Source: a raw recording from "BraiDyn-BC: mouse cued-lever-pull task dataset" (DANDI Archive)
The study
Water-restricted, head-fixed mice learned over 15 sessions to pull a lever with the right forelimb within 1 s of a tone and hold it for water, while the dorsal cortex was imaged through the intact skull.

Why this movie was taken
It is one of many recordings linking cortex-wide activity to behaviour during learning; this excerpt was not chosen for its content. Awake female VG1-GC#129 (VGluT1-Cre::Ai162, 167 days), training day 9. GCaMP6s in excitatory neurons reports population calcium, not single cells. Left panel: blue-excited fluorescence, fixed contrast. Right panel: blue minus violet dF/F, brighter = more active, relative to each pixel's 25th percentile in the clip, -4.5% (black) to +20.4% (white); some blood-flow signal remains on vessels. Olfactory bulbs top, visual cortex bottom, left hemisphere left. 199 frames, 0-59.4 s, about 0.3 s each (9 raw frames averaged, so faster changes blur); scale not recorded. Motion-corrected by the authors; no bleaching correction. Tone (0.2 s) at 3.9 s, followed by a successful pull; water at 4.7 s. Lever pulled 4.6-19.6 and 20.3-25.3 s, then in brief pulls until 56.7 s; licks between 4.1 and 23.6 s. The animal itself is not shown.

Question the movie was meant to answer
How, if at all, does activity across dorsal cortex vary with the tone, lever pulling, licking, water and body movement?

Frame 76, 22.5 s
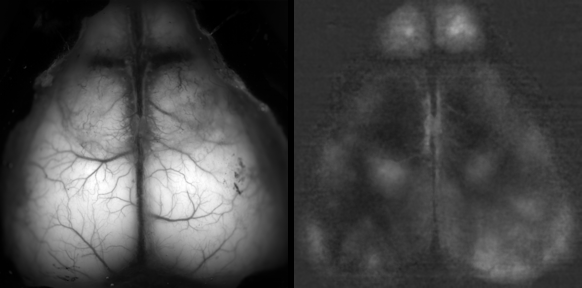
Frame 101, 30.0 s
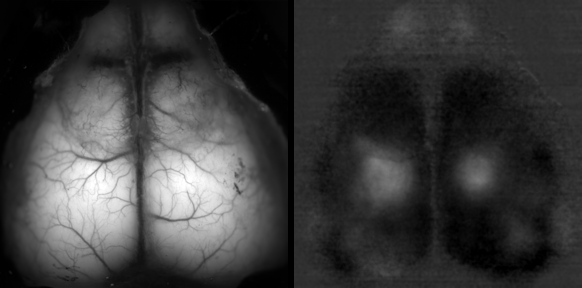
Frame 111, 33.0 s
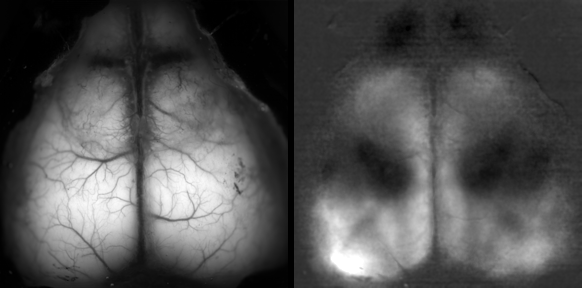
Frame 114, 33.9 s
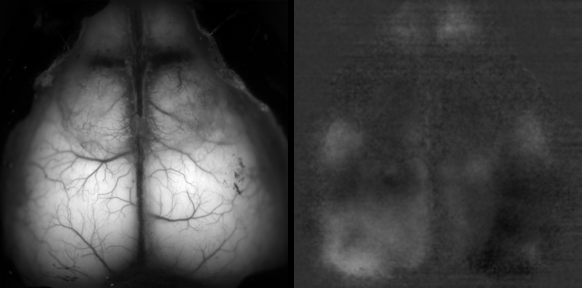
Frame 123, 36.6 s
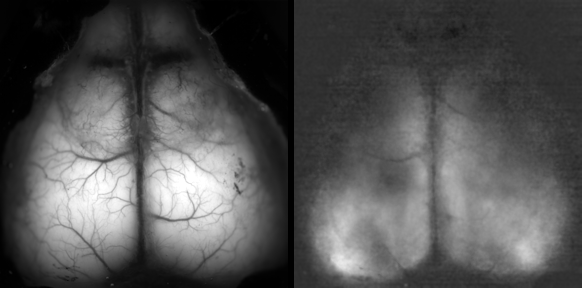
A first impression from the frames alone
Limb cortex is strongly low just before many self-paced pulls, then recovers at the pull. Seen in frames: limb and often forelimb-orofacial cortex is below its usual level at 20.1, 27.0, 33.0, 37.8, 40.5, 44.1, 49.2 and 55.8 s. Recorded pulls follow within about 0.2-1 s, and the lows fill in around them. The effect is bilateral for a right-forelimb lever. At 37.8 s the lateral areas had been only weakly active, so blood flow following their own activity is an incomplete explanation. Inference: this may be pre-movement inhibition that holds the limb still, loss of touch and joint input during immobility, or a release-related low that precedes the next pull simply because pulls recur often. The 30.0 s frame is an exception, since hindlimb-trunk patches are high just before the 30.3 s pull.

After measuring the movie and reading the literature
Limb cortex is quiet between paced lever pulls
In one mouse that often pulls a lever about three seconds after letting go, limb and face cortex on both sides was lower than usual before most pulls (35 of 44 over three sessions) and rose at the pull, but most of that low looks like settling after the previous movement and similar lows occur with no pull nearby.

What cannot be tested here comes first: there was no EMG, spiking, interneuron signal or paw video, so cause is open, and the pattern is counted in one mouse.

After a long rewarded hold, this mouse makes short unrewarded pulls often about three seconds apart. Limb/trunk cortex in the 0.6 s before the pull is below its median for 12 of 14 pulls but in its lowest eighth for only 5 of 14, and it rises at all 14. The average low is beyond every circular shift, also for the late brief pulls alone, and is bilateral. Five of the reader's eight frames hold in limb cortex; 49.2 s is not low. Two other sessions of the same mouse repeat it, 23 of 30 pulls below median; other mice do not show it as a rule. The low is in blue light alone and under any violet weight, and motion is negligible. Baseline choice sets the zero, averaging blurs 0.3 s, and neither creates the pattern.

Does the low belong to the coming pull or the last one? After release the signal falls for about two seconds and then levels off. In 30 waits the last step before the pull is down in only 16, p=.22. Matched continuing waits are not reliably higher (p=.21). Against this, a stratified frame test finds a small extra low of -0.74% (p=.04, optimistic). Most of the low is therefore shared with waiting in general; a small pull-related part remains possible.

The task explains the rhythm: any pull postpones the tone by 3-4 s. The mouse seems to stay still and then pull early. Limb signal tracks the load sensor, so I infer that limb and face cortex lose movement drive and feedback and settle to a floor. In other mice clear lows come 13 s from a pull, or in a clip without any, which meets the first reader's refuting condition for a pull-specific low, subject to unknown fine movement.

The retrosplenial rise before pulls is weak: significant pooled (p=.003) but not in this movie alone (6 of 10, p=.32), nor in matched waits.

The nearest paper, PMC9671502, reported motor-cortex inhibition before lever pulls with a 3 s lockout and reduced movement. It also saw a negative phase after 15 s without pulls, which speaks for true pre-movement inhibition in that task and lowers my confidence in decay alone. The source paper plots pull-aligned activity from -1 s without mentioning this low in the passages read. Real in this mouse, largely known, and its cause is not shown.

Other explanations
1. Active pre-movement or withholding inhibition, about 25%. For: the small stratified effect (p=.04 optimistic); low free frames are followed by a pull within 1.2 s more often (81 vs 40%, 82 vs 36%, 62 vs 51%), though confounded with time since release; the 15 s-lockout result of PMC9671502. Against: three other tests show no resolved dip; lows with no pull near in other mice, e.g. rec_16131122 at 30.0-30.9 s, -9.5%, next pull 13.0 s later, its deepest low; rec_16131059 at 31.5-33.9 s, -6.6%, no pull in the clip. Whether those mice were still at sub-second scale is unknown. Excitatory calcium cannot show inhibition.
2. Blood-flow residue or over-subtraction, about 5%. For: estimated violet anticorrelates with the panel in these ROIs (r -0.44 to -0.81); blue itself carries delayed haemodynamics. Against: low independent of violet weight. Limb ROIs are 4-10% saturated in the left panel, so the weight test used lateral ROIs only.
3. Arousal, sniffing or body state as sole cause, about 5%, probably overlapping. For: olfactory bulb falls with limb cortex (r .67-.74). Pupil and breathing untested.
4. Motion, repeated frames, display fault: excluded.

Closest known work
Nearest: PMC9671502 (Mitelut 2022; opened). Head-fixed water-restricted GCaMP6 mice, widefield imaging, self-initiated lever pulls, 3 s lockout with interval peaks at 3 s in four of six mice. Reports motor-cortex inhibition from about 5 s before pulls, limb cortex generally most informative, reduced body movement, 'counting'/withholding as one interpretation, and says oscillations are likely enforced by repetitive recent pulls. Same: low before paced pulls in stiller periods. Differs: uncued rewarded pulls, and no hemodynamic subtraction was described in the passage read; here premature pulls in a cued task, violet-subtracted, in one mouse. Left as new: only the whole-cortex pre-pull map in that setting (limb/face low, retrosplenial and medial frontal high), in one mouse.
PMC8285666 (opened): cue-triggered orofacial cortex suppression that helps withhold licking; causal and with units, different task.
PMC12871110 (opened): pre-movement cortical motifs including retrosplenial, spontaneous forepaw movement; no limb low in the passages read.
PMC12005370 (abstract only): rat motor cortex and striatum in waiting.

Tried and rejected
Motion, repeated frames, violet reweighting: do not explain the low. Circular shifts and late-window null: low persists. Three tests for a pull-specific extra dip negative, a fourth weakly positive (-0.74%, p=.04 optimistic). Retrosplenial rise before the pull: pooled p=.003, but main 6 of 10, p=.32; day 8 11 of 13, p=.02; day 4 5 of 7, p=.30; pull-matched p=.22; frame-stratified p=.047 optimistic; pre-pull level against circular shifts not significantly high in main (0.963 of shifts lower or equal). I no longer use it as evidence against decay. Medial frontal pre-pull level is not different from shifts in main in the ROI used. Other-mouse ROIs were placed by eye. One script stopped partway; rest redone in a check.

